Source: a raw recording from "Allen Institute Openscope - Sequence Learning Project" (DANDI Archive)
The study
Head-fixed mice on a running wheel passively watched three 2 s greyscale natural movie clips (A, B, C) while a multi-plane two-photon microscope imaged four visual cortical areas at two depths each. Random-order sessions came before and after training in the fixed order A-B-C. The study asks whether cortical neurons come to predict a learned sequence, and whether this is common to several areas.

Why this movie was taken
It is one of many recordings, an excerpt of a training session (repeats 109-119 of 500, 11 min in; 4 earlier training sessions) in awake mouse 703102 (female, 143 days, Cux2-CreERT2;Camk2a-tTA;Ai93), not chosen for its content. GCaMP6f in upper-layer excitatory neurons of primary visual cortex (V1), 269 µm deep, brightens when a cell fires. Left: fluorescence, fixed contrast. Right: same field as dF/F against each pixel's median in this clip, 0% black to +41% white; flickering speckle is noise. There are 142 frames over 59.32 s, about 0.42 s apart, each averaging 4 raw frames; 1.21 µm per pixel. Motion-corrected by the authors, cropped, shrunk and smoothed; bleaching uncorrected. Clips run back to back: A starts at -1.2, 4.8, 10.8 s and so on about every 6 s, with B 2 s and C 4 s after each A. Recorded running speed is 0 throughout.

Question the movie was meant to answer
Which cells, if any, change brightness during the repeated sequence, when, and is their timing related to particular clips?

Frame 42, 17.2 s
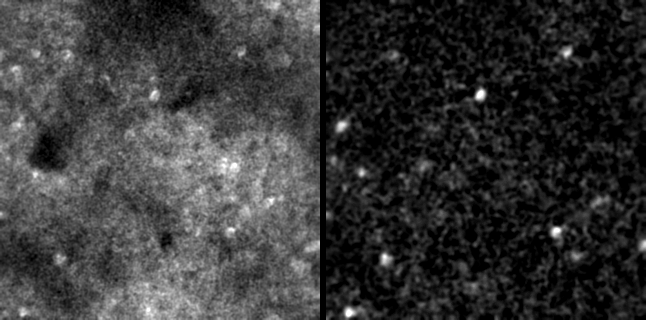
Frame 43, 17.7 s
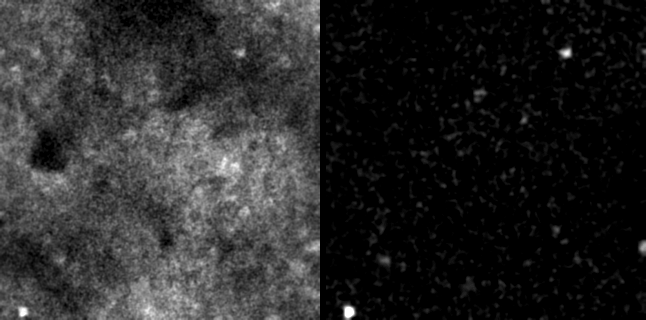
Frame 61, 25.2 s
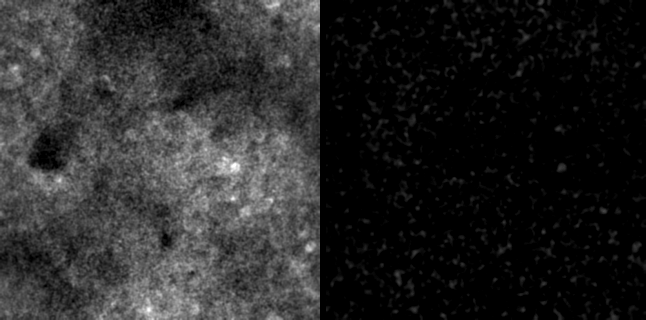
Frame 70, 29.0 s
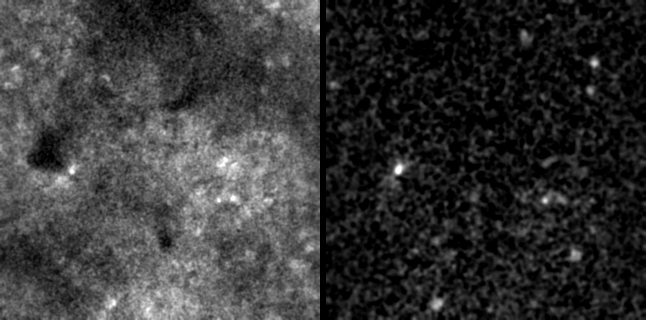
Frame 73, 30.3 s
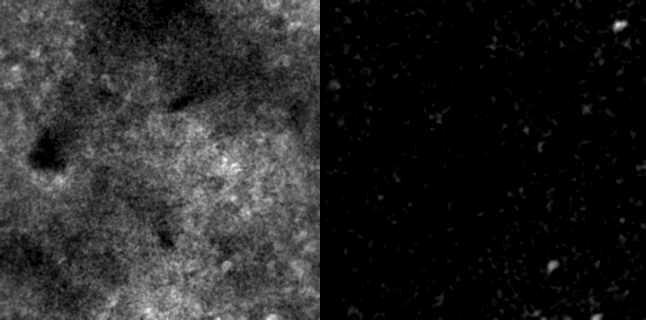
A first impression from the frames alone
Two distant neurons repeatedly become weakly active together late in A, as the diffuse signal falls. Seen: both are faintly active at 12.2, 24.0-24.4, 30.3 and 42.1 s, all 1.2-1.6 s into A. The lower one also appears at 18.5 s, 1.7 s into A. In the 30.3 s frame they are among the very few visible cells while the diffuse signal is low. Inference: they may share a preferred moment of A or belong to one functional ensemble. They are far apart, so neither signal can be spill-over from the other. Their weakness and timing against a low background suggest a few reliable spikes, perhaps a more consistent code than the large bursts.

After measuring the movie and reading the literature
Two distant visual neurons fire together in A
In one minute of one recording, two visual-cortex cells 0.3 mm apart lit up together about 1.2-1.5 s into the same movie clip in five of nine complete repeats, most simply because both respond to the same moment of the clip, and neither did so in short excerpts from two other days.

What could not be tested comes first. Only 9 complete repeats of 500 are here, clip A in random order in the same session is missing, and so is the pupil. And one available test came out against a lasting code: in the same plane of the same mouse, two days before and five days after, neither cell responded late in A in 0 of 9 and 0 of 5 presentations. Planted responses of the weaker recorded size were recovered in all of them, so the absence is not poor sensitivity at those positions, although the later day's match is weaker.

What is seen is solid. Two V1 cells 300 µm apart brighten together late in A in 5 of 9 complete repeats; the upper one alone makes 6 of 9. The upper cell's onsets fall 1.17-1.49 s into A. Peaks are 14-29% dF/F, remain without background subtraction, and none of 300 random patches did this. Motion and focus are steady. The lower cell also fires outside A. The diffuse signal is low late in A but was rising in half of the event frames, so that part of the title holds only loosely.

The ordinary reading is that both cells respond to the same moment of A with variable strength (0.62). Shared moments are not peculiar to this pair: another distant pair co-fires about 1 s into B in five cycles. V1 cells are known to respond to repeated movies in brief, precisely timed episodes that overlap between neurons and vary in gain (PMC8397750). Only this instance is left as new.

Whether the cells are one ensemble is unsettled. Their strengths correlate across repeats (0.81), mostly because both are on for one run and off outside it; within the run it is 0.36. Keeping each cell's phase and shuffling its repeats gave two such pairs in 0 of 500 trials, which favours shared changes across repeats. A slow global state explains that equally: both pairs are silent in the last two complete cycles, and they share active cycles 3 and 5. Shifting all traces independently yields at least one such pair in 11% of trials, so the single pair, found by looking, is weak evidence of an ensemble.

Weakness does not mark reliability: a cell with twice the peak locks in six cycles. Frame averaging cannot make two distant cells brighten, but it limits 'together' to about 0.4 s, and the excerpt's limits may shape the apparent run.

No publication of this dataset was found. The decisive test is the average over all 500 repeats and the random-order block, with the pair's correlation conditioned on phase and pupil.

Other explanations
1. The two cells are switched on and off together, as an ensemble (0.15). For: per-repeat strengths correlate 0.81 over nine repeats (p 0.003, after selection). With each ROI's phase kept and its repeats permuted, a distant pair sharing 5 or more cycles arose in 3% of 500 trials and two such pairs, as observed, in 0 of 500. Against: within the six-repeat run the correlation is only 0.36 (n=6); L fires without U at 9-10.5 and 14.3 s.
2. Slow global state, arousal or gaze (0.15). For: it would also produce the permutation result; both pairs are silent in repeats 8 and 9, and events elsewhere are commonest early (72 and 78 ROI-frames in the first two cycles, then 18-64 until the last full cycle at 22). Against: this pair is silent in cycle 1, among the busiest; the second pair is active in cycles 0 and 1. But the pairs overlap in cycles 3 and 5, so this does not exclude it. Running is 0; pupil not available.
3. Learned prediction of the coming B (0.05). Four training sessions preceded. No test possible here.
4. Chance selection (0.02). For: independently shifting every trace gives at least one distant pair sharing 5 cycles in 11% of 500 trials, so one such pair alone is not remarkable; two occur in 1.4%. Against for timing: U's six onsets; within-cycle shuffling gave 5 or more repeats in 1 of 1,700 traces.
5. Motion, focus, neuropil or display artefact (0.01). Against: checks.

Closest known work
PMC8397750 (Xia et al. 2021; passages and Results opened): nearest. Mouse V1 two-photon imaging of a repeated natural movie; sparse, well-timed response episodes (median 0.66 s), overlapping in time between neurons, with gain varying by episode while timing stays precise. Same: brief moment-locked responses shared by separate cells, variable in strength. Different: 30 s movie, GCaMP6s, weeks. Left as new: only the instance, a named pair 300 µm apart co-active in 5 of 9 successive repeats of a trained 2 s clip.
PMC8397766 (Marks and Goard 2021; passages opened): V1 movie responses drift across sessions and local correlations change. Same direction as the absence on other days; different timescale and sampling.
PMC8376248 (2021; passages opened): fewer than half of layer 2/3 cells stay active between sessions and some ensembles are transient; larger, statistically defined ensembles.
PMC10619982 (Purandare and Mehta 2023; passages opened): 97% of V1 cells have movie-fields, most also in immobile mice; electrophysiology.
PMC10849505 (Knudstrup et al. 2024; abstract and start of introduction opened): sequence training in V1 layer 2/3 makes representations sparser and less correlated, with predictive stimulus-locked bias; results not read in detail.

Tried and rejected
- Neuropil subtraction: factors 0, 0.5, 0.7, 1 and 1.3; peaks stay.
- Projection and averaging: left panel, not the dF/F display, was measured. Averaging four raw frames (0.42 s) cannot create activity in two separate places, but it hides lags under about 0.4 s, so 'together' means within about one frame. dF/F against the clip median could rescale but not create the peaks. Excerpting matters more: 9 complete repeats of 500, so the apparent run of six and its end may be an effect of where the clip was cut and looked at.
- Earlier argument withdrawn: the second pair does not use wholly different repeats; U and L reach the ROI threshold in cycles 2,3,4,5,7 and the second pair in 0,1,3,5,6, sharing 3 and 5.
- Earlier statement withdrawn: neuropil was not low at every event.
- Cross-day matching: first try crashed; then local match r 0.92-0.93 (earlier day) and 0.78-0.81 (later day; weaker). Control: registered ROIs active 29/74 and 28/83, random positions 43/269 (16%) and 36/297 (12%), so the mapping is informative. Within ±5 px the pair has at most 1 late-A hit.
- 'Weak means more reliable': peaks at the 28th and 35th percentile of 85 ROIs, but larger ones lock as often ((121,260): 6 cycles, peak 0.31). Not supported.
- 'A few spikes': untestable at 0.42 s without spike calibration.
- Pairs sharing 3 cycles: 7 seen against about 6-12 by shuffling; not evidence.

